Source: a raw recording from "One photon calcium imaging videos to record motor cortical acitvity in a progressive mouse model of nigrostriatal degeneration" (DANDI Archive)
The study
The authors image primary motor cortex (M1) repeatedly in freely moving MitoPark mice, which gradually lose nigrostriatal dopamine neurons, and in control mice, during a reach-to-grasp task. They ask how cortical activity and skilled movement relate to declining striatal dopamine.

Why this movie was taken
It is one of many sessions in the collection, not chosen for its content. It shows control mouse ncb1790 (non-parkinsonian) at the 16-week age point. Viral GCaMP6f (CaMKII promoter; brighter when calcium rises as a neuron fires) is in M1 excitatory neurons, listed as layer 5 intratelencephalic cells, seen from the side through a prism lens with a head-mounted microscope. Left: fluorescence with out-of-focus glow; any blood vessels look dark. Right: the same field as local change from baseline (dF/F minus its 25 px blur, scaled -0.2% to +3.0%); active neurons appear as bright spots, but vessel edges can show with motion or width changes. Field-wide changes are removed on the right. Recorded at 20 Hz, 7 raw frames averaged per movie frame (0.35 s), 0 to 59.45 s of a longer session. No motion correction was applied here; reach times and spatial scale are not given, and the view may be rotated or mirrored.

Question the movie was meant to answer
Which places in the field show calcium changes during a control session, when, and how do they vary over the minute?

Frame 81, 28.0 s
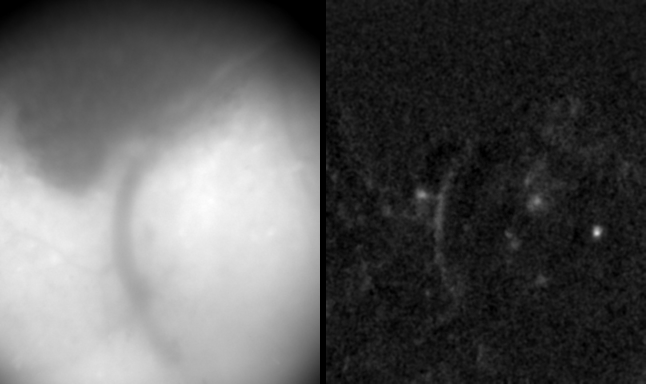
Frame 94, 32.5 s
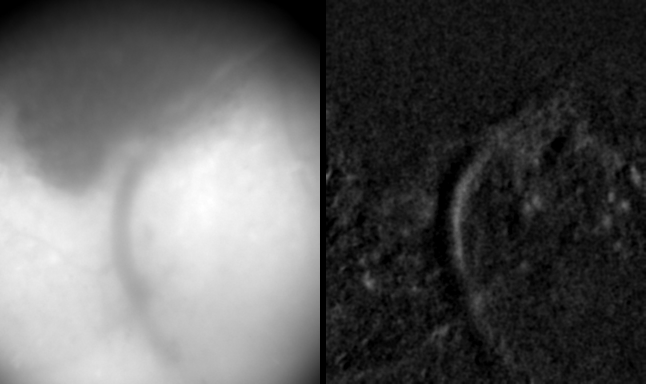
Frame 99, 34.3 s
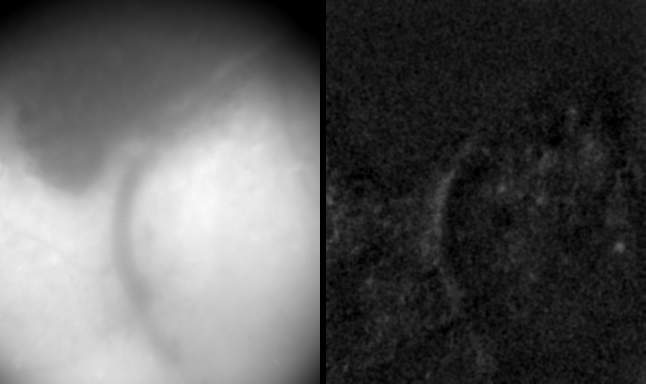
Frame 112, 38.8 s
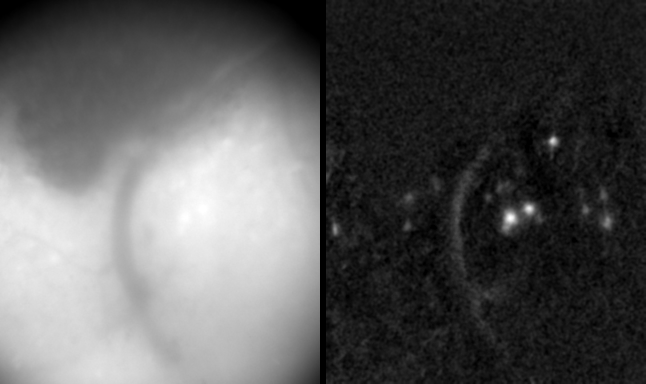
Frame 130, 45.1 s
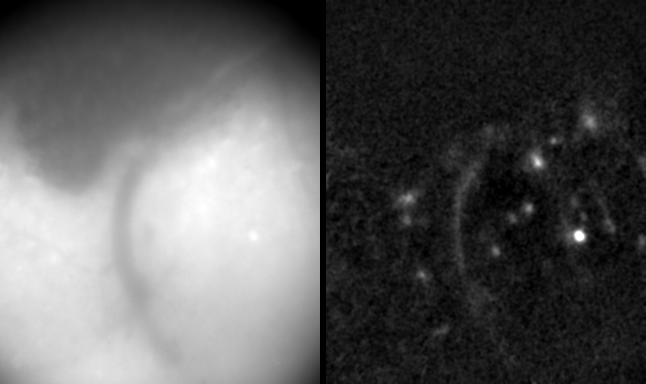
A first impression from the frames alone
A neuron across the vessel bursts only when one central cell is also active, four times in the minute. Seen: the compact cell's four short bursts (near 21.7, 35.5, 40.6 and 57.4 s) each fall when the central-cluster site nearer the vessel is lit (22.0, 35.3, 38.8-42.3 and 57.7 s frames). A softer neighbour above the compact cell is also lit in the last three. The central site also fires without it near 17 s, so the relation looks nested rather than symmetric. The notes treat these as separate short bursts. Inference: a fixed functional link or shared input between cells well apart, which would be more specific than the weak population-wide synchrony in the summary. Four coincidences chosen by eye from many pairs could be chance.

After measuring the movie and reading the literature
Two distant motor cortex cells share common bursts
In one minute from a healthy mouse's motor cortex, a small cell on one side of a blood vessel tended to brighten together with a cell on the other side, but three other distant cells matched it about as well or nearly so, so this looks like shared group activity and not a special two-cell link.

What could not be run comes first: the full session, reach times and fully demixed traces were not available, and the pair could not be retested with confidence in another session. What came out against a special pair: once other partners are accounted for, little is left.

The four flashes of the small cell at (82,227) are real, 0.7-1.2% in both panels and unchanged by motion correction. But there are six, including one at 2 s and a weak one at 17 s. The 17 s one matters, because it was the reader's example of the central cell firing alone.

The "central cell" is a mixture. One source, A, near (183,217), lights at 17, 22, 36 and 57 s; another at (189,221) lights at 49-51 s with the small cell silent; the 40 s signal is clipped. A and the small cell correlate at 0.70, or 0.60 with motion regressed, and in each half of the clip (0.72 and 0.52). "Only when A is active" is threshold-dependent: 5 of 6 events at a loose threshold, 3 of 6 at a strict one.

The relation is not private. Of 52 distant sources, 4 reach r >= 0.5 with the small cell; no shifted version gives more than 1. Partners picked in one half of the clip still match in the other (0.65 and 0.75). Given the other partners, A's link is 0.02-0.06, while (277,195) keeps 0.39 and (280,253) 0.32. Against this, one split-half version left 0.29 for A in both halves; a second left 0.25 and 0.03. So a weak extra tie is not excluded, but A is not the cell's closest partner. Group membership is loose too: individual partners join 3 to 5 of 6 events at the strict threshold.

Could the processing have made it? Unlikely. The left panel, without the 25 px blur, gives 0.55-0.62 with A and three partners, and 56 background spots give 0 of 1452 strong pairs. Averaging to 0.35 s hides order, and a one-minute excerpt with six slow events puts p values at the floor of the test.

Distant strongly correlated pairs exceed the null in all six movies. In the same mouse two weeks later the candidate pair does not co-fire (r = -0.17), identity uncertain.

The co-activity is seen; its cause, common input or behaviour, is untested, and image shift did not predict it. Distance-independent co-activity of deep motor cortex cells is published in macaques (PMC12192352), and the source preprint measures pairwise correlation in these IT neurons (PMC13252005). Only this instance is left as new.

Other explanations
1. Specific compact-A link. For: r 0.60-0.70; split-half residual 0.29, p = 0.015, in both halves. Against: residual 0.02-0.06 given the four other partners, and 0.03 in the second half; an earlier version 0.23, p = 0.10; (277,195) and (280,253) keep larger residuals; A misses 3 of 6 events at the strict threshold. About 7%.
2. Chance among slow traces. For: six events, p values at the test floor, 18 far pairs higher. Against: maximum-partner shift null, split halves, 4 partners vs shift maximum 1. About 10%.
3. Motion, processing or optical artefact. For: compact r with x shift 0.40; vessel edges in the seed map. Against: r 0.60 after motion regression; background ROIs 0 of 1452 far pairs at r >= 0.5; left panel, without the 25 px blur, gives 0.55-0.62 with A and three partners. About 5%.
4. Nested firing (compact only if A). Rests on the loose threshold, A's 33% duty and merged sources. About 3%.

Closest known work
Nearest: PMC12192352 (passages opened), one-photon microendoscopic GCaMP6f in macaque SMA/M1 deep layers; cell pairs co-active at rest and during reaching, unrelated to distance. Same: distant co-active deep motor cortex cells by this kind of imaging. Differs: species, Jaccard index, many sessions. Left as new: only this instance in one mouse.
PMC13252005 (source, passages opened): pairwise Pearson distributions for the same population; no single pair in the passages read.
PMC13331482 (passages opened): intermingled subpopulations with shared reach profiles; layer 2/3, two-photon, head-fixed.
PMC10601372 (passages opened): L5a IT neurons encode a lever movement; nothing on pairs in the passages seen.
PMC8376248 (abstract only): visual cortex ensembles, some stable, some transient.

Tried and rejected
- Left-panel traces for central cells at 38-43 s: up to 91% of pixels at (203,208) and 70% at the near-vessel site are at 255.
- First detector missed the near-vessel source; its "centL" r 0.38 is the other central cell; replaced in a check.
- Raw seed map: peaks include vessel edges and noise; many also pass the shift test, so that p alone is weak evidence.
- Lead-lag: 0.71 at -1, 0.70 at 0 frames; no usable direction.
- Head-motion proxy: no correlation.
- Claim that five or six sources join all six events: not upheld; narrowed.
- (214,219) as a firm member: its image overlaps a neighbour, residual -0.02.
- (9,230) and (280,253): dim or displaced in some event images.
- 18-week matching: fields register (activity-map r 0.42 vs median 0.07), compact cell ambiguous.

